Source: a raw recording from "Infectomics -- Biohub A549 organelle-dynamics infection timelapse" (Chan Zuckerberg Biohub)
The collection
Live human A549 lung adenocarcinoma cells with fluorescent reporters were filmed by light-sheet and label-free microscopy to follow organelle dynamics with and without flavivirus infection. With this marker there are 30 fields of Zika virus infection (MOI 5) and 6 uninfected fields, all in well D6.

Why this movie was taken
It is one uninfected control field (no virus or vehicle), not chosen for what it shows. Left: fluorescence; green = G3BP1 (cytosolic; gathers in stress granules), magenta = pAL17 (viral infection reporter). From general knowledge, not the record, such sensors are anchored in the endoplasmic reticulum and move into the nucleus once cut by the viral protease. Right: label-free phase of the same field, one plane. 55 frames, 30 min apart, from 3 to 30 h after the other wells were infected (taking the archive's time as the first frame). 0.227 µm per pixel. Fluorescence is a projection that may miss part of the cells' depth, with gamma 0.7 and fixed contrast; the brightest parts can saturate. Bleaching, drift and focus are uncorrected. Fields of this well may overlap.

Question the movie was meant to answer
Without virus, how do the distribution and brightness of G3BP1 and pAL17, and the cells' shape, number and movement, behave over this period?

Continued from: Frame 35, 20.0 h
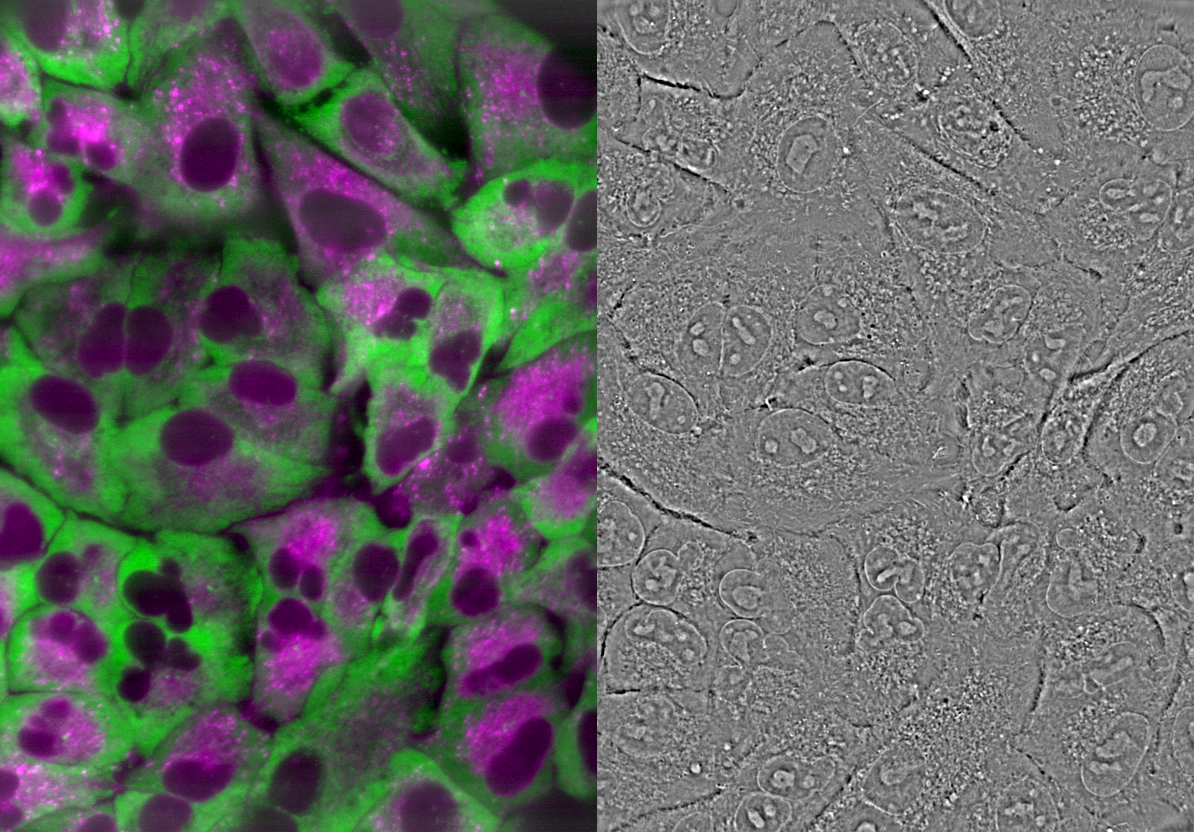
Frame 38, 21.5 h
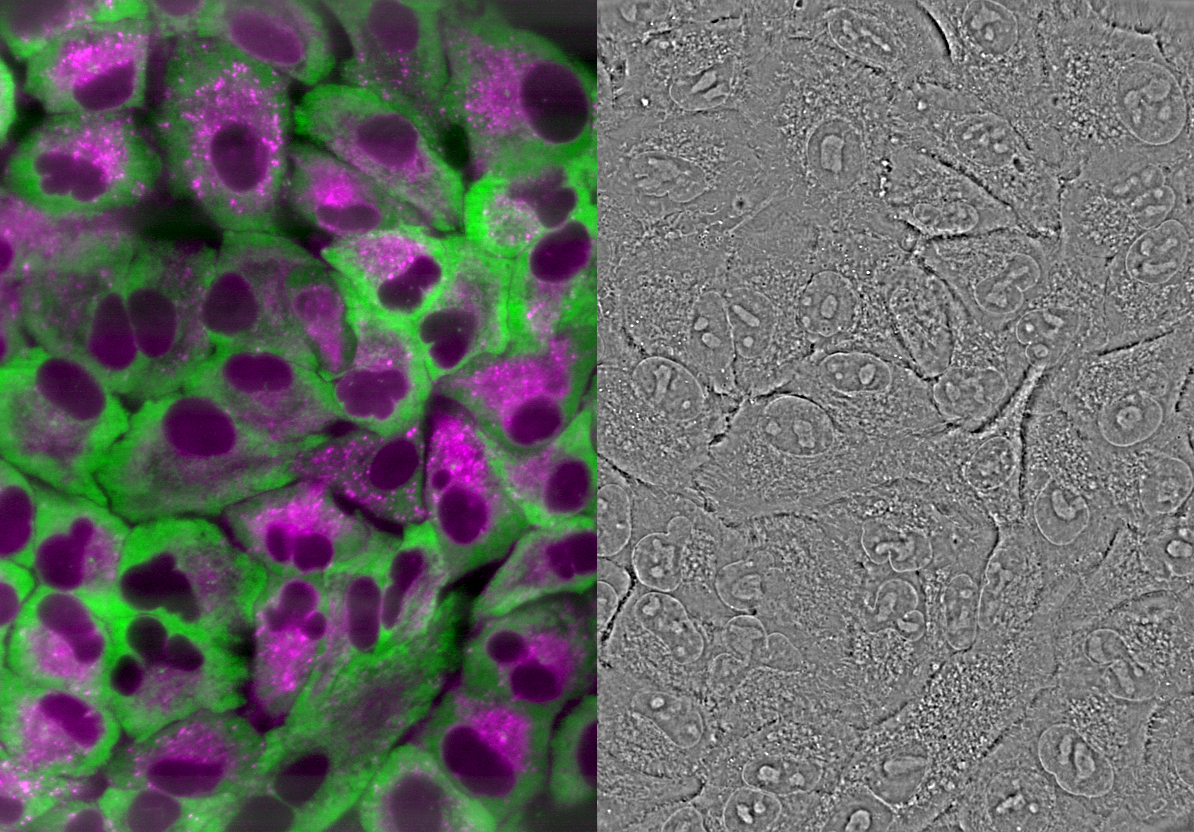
The elongated cell at the upper gap divides, and this time the run-up to envelope breakdown is visible. At 20.5 h its nucleus rounds and notches, with pAL17 puncta in the notch and a denser cluster on the opposite side, suggesting organelles gathered at two separated centrosomes. By 21.0 h it is a sphere with condensed chromosomes. By 21.5 h one daughter has a G3BP1-excluding nucleus beside clustered pAL17. An elongated, pAL17-rich profile on the other side of the G3BP1-rich neighbour is probably its sister, squeezed into or over the sheet. Its nuclear area is pAL17-bright, but overlap is likelier than cut sensor.

A daughter of the cell that divided at the lower gap, born by 19.0 h, changes its nucleus from a broad oval to a scalloped outline by 20.5 h. Lobing can thus appear after a nucleus has re-formed, here about 1.5 h after division. Either early-G1 remodelling or cytoskeletal force as the cell squeezes upward could cause it. The upper-left daughters' nuclei consolidate, whereas the lower-left nuclei stay lobed.

The punctate cell spreads into the lower gap as its pAL17-rich neighbour advances alongside. Stress granules remain absent.

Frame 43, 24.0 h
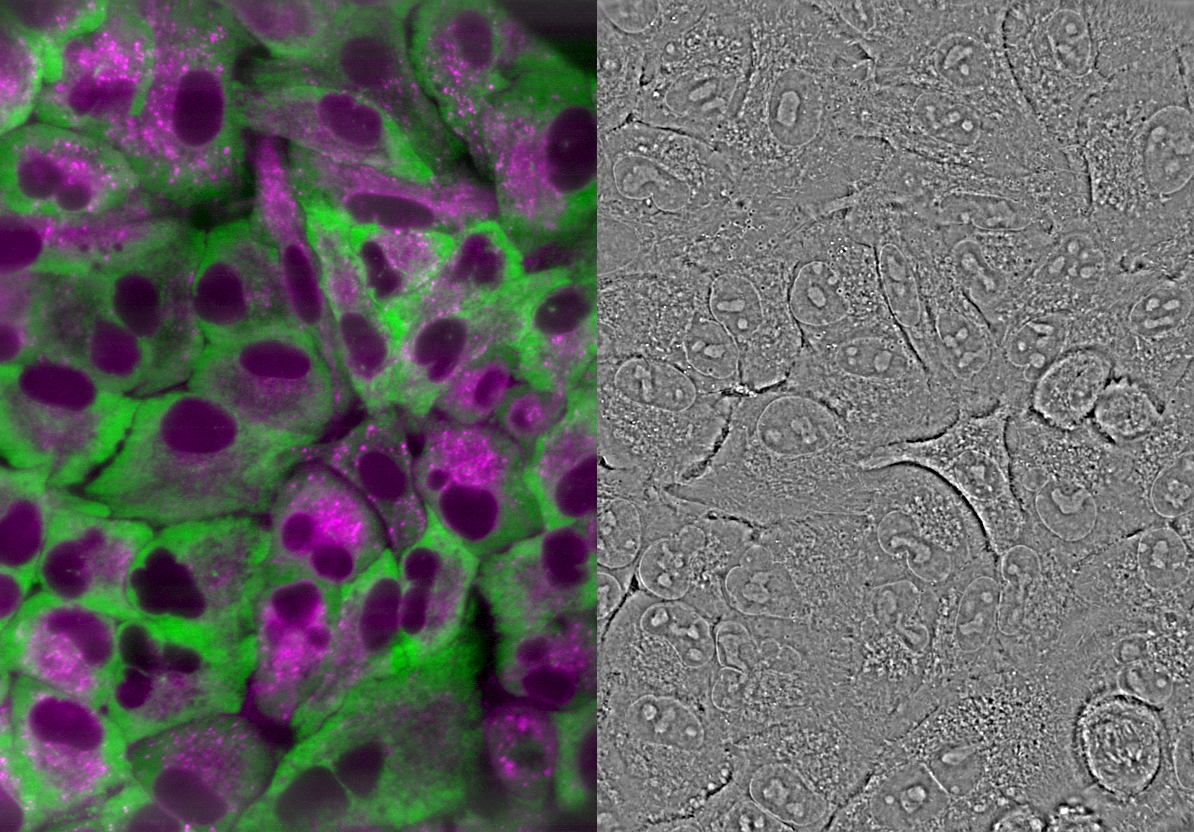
The cells keep proliferating as the sheet closes, and two more mitoses are complete. The pAL17-rich cell at the right draws in its margins by 23.0 h with its nucleus intact, is a sphere with an irregular central chromosome region at 23.5 h, and is two rounded daughters with small nuclei by 24.0 h. A cell at the lower edge, nucleus visible at 23.0 h, is a smooth dome filled with G3BP1 at 23.5 h and two knobbly pieces at the field's edge by 24.0 h, most likely daughters. A large cell at the lower right follows, reaching a sphere with condensed chromosomes and no nuclear outline at 24.0 h.

The elongated pAL17-rich sister now shows a clear, pAL17-low nucleus from 22.5 h, supporting overlap over cut sensor. It lengthens into a thin spindle between neighbours, its nucleus stretching too, and its probable sister also elongates. They may be squeezing through the crowded sheet.

The scalloped nucleus of the lower-gap daughter smooths to an oval by 23.0 h, four hours after its birth, so lobing can be reversible within early interphase, while lower-left nuclei stay lobed. The punctate cell in the lower gap develops a sharp leftward arm and concave edges, suggesting tensioned actin. Stress granules remain absent.

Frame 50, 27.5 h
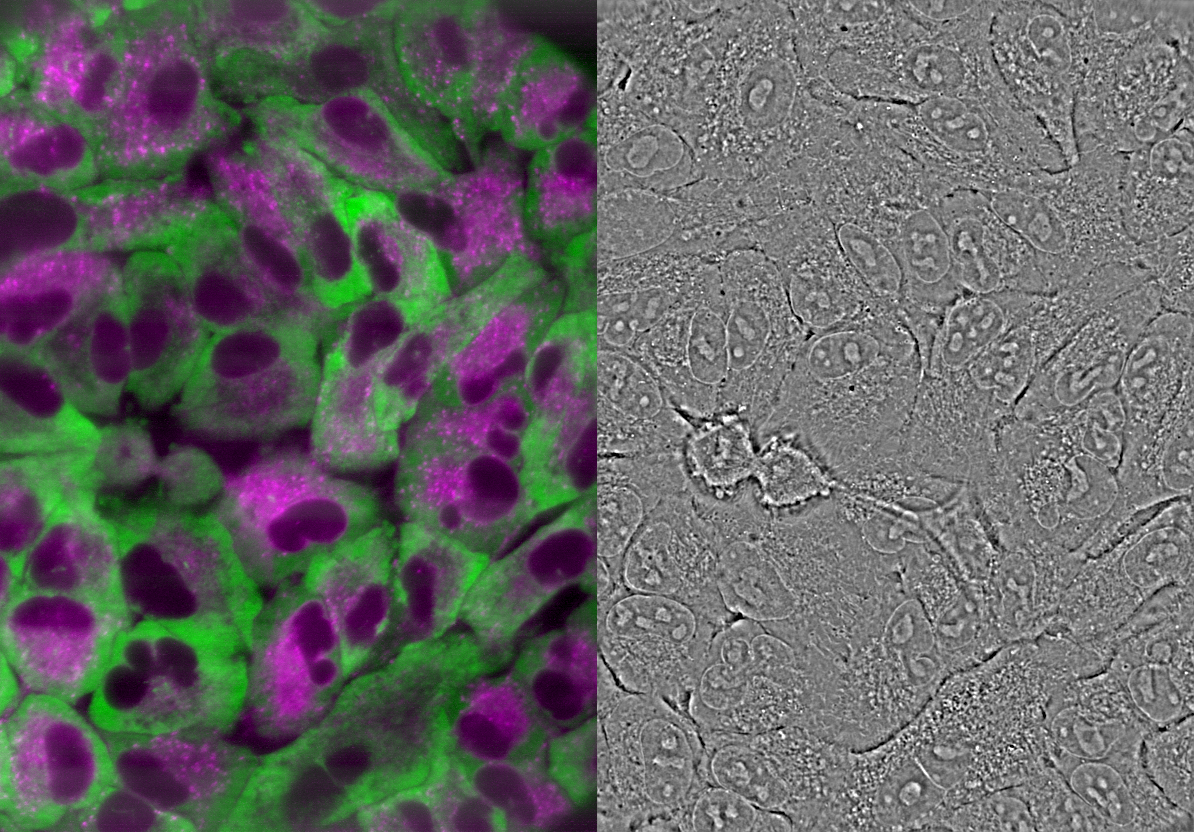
The large flat cell bordering the central gap divides, showing that mitosis continues even as the sheet crowds. Its nucleus is intact at 26.5 h. By 27.0 h G3BP1 has entered the former nuclear area while the cell is still angular, and by 27.5 h two knobbly lobes are joined by a narrow waist, as the actomyosin ring nears the end of cleavage. Its withdrawal reopens substrate. The lower-right sphere becomes two cells by 24.5 h. A cell at the upper right edge rounds at 26.0 h, with pAL17 puncta flanking its condensed chromosomes, and is two daughters with G3BP1-excluding nuclei by 26.5 h.

Beside the gap, the pAL17-rich cell's two apparent nuclei prove to be one bent nucleus by 25.0 h, its middle probably hidden by overlying pAL17. The punctate cell narrows and fades in fluorescence as G3BP1-rich neighbours advance, probably overlapping it. The thin spindle cell shortens and its nucleus rounds, so its stretching was reversible.

Lower-left lobes and a micronucleus-like body persist. Stress granules and a pAL17 nuclear shift remain absent.

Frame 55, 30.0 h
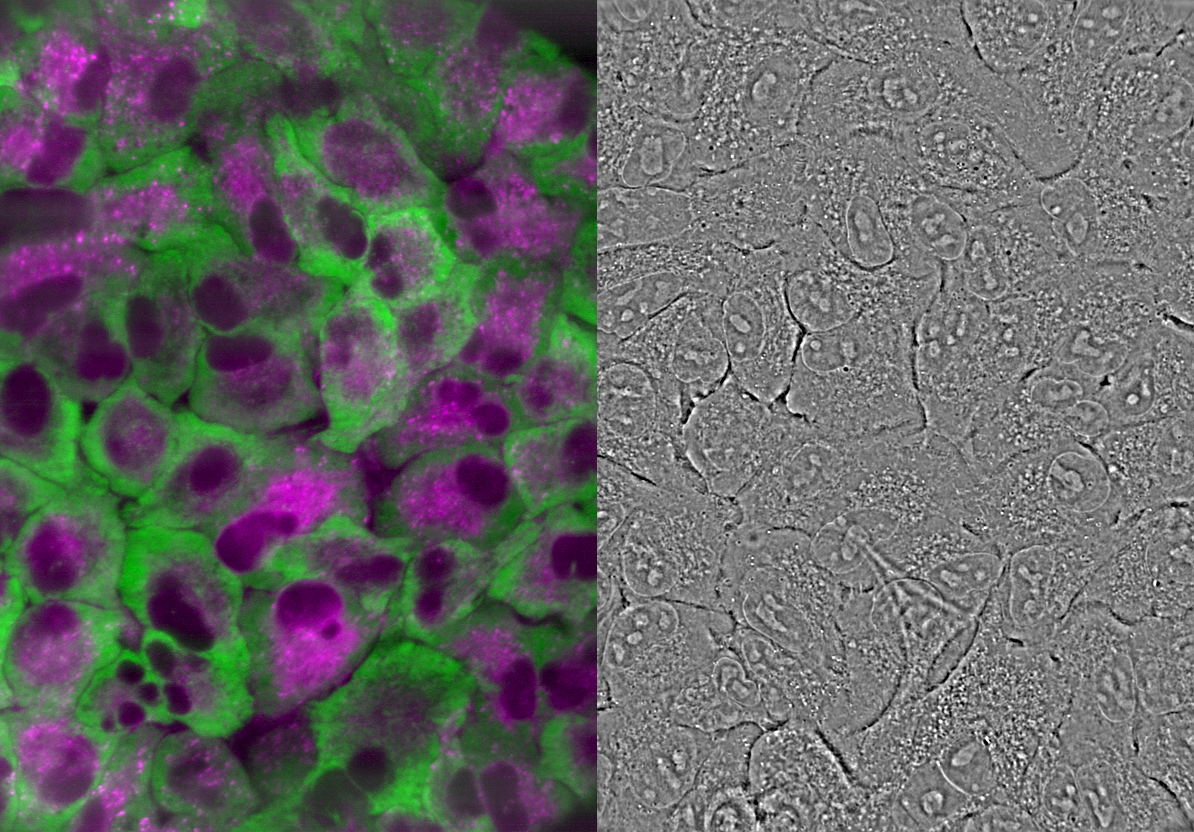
The lower-left cell with the long-lobed nucleus divides, and its nuclei re-form in pieces. Its lobes are gone by 28.0 h, leaving an irregular G3BP1-poor chromosome region, and by 28.5 h it is two knobbly rounded daughters. From 29.0 h several separate bodies exclude G3BP1, so import probably works, but they have not merged by 30.0 h. Missegregation is likely; with no clear boundary between the daughters, late furrow regression is also possible. Lobing evidently did not prevent mitosis.

The central cell completes cleavage by 28.0 h, and its daughters spread back over most of the gap. A nearby pAL17-rich cell consolidates its nuclear lobes into one round nucleus without dividing, though a small separate body remains. At 30.0 h a cell near the lower edge has drawn in its margins and lost its nuclear outline as G3BP1 enters, so it is probably starting mitosis.

pAL17 rises over several nuclei, including one near the top, but patchily and with G3BP1 haze in places. Overlying cytoplasm in crowded, perhaps taller cells is likelier than cut sensor, and the typical nucleus is no brighter than at 3 h. To the end, uninfected cells proliferate without visible stress granules.

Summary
Uninfected A549 cells crawled into open substrate and divided until the sheet was nearly closed. From 3 to about 18 h, margin cells advanced behind ruffling lamellae, switched fronts within an hour and pulled in their tails; a last gap reopened briefly at 27.5 h when a bordering cell divided. I followed about 23 divisions, a few at the field's edge less certain. The first came at 6.5–7.5 h, clusters at 15–16 h and 18.5–20 h, and the last ended by 28.5 h; another cell was probably entering mitosis at 30 h. Typically a cell drew in its margins, G3BP1 entered the nuclear area as the envelope broke down, and two knobbly daughters appeared about half an hour later. They flattened and usually cleared G3BP1 from their nuclei within an hour, implying resealed envelopes and resumed import. Otherwise G3BP1 stayed in the cytoplasm without visible stress granules. pAL17 puncta gathered beside nuclei, around mitotic chromosomes or toward moving fronts. No cell visibly died.

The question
The movie answers this clearly for shape, movement, G3BP1 distribution and the absence of a pAL17 nuclear shift, and only partly for brightness. G3BP1 remains diffuse and outside interphase nuclei at 3, 10, 20 and 30 h, entering nuclear areas only around mitosis (sphere and chromosome plate at 15 h). pAL17 stays perinuclear and punctate, and the typical nucleus is no brighter at 30 h than at 3 h, although several look hazy late. Overlying cytoplasm is likelier than cut sensor, because such brightening reversed when neighbours moved at 18.5–20 h. An infected field with the same contrast shows the contrasting case: by 12.5 h many nuclei outshine their cytoplasm in pAL17, and by 17.5 h some cells hold clear G3BP1 granules. Neither appears here. Brightness trends stay unresolved: pAL17 steps down at 8.5 h and up at 17.5 h in this field, two other uninfected fields and the infected one, so those steps are imaging, and bleaching, height and focus are uncorrected. Cell number clearly rises, uncounted, and shapes become compact. This is one field.

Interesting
1. Daughters often re-form lobed or fragmented nuclei (10–12.5, 15 and 28.5–30 h), some with micronucleus-like bodies. Some consolidate; others keep their lobes for hours and still divide. One daughter's nucleus became scalloped about 1.5 h after division and smoothed by 23 h. Two cells were already multilobed at 3 h, and other fields also show lobed nuclei in their first frame, so the trait does not need this filming. It could reflect missegregation or cytoskeletal force, with light stress at most adding to it. I am sure of the shapes, not the cause. Test: film H2B and lamin markers at lower light doses, and compare unfilmed cells.

2. pAL17 puncta repeatedly faced the new front of the triangular cell in the upper gap (14–17.5 h) and flanked chromosome plates (15, 18.5 h). Microtubules may position these organelles, helping both daughters inherit them. The pattern is fairly sure; their identity is unknown. Test: add lysosome, ER and centrosome markers, then nocodazole.

3. One G3BP1 spot over a nucleus was faint at 3.0 h, peaked at 4.5 h and vanished by 6.0 h, just before mitosis. A weaker spot lay over another nucleus at the right edge from about 22 to 25.5 h and became a streak in line with an indentation of the nuclear edge. This makes a cytoplasmic fold a real alternative to a condensate. Confidence is low, from two cells. Test: faster three-dimensional imaging with a second granule protein, poly(A) RNA and a lamin marker.

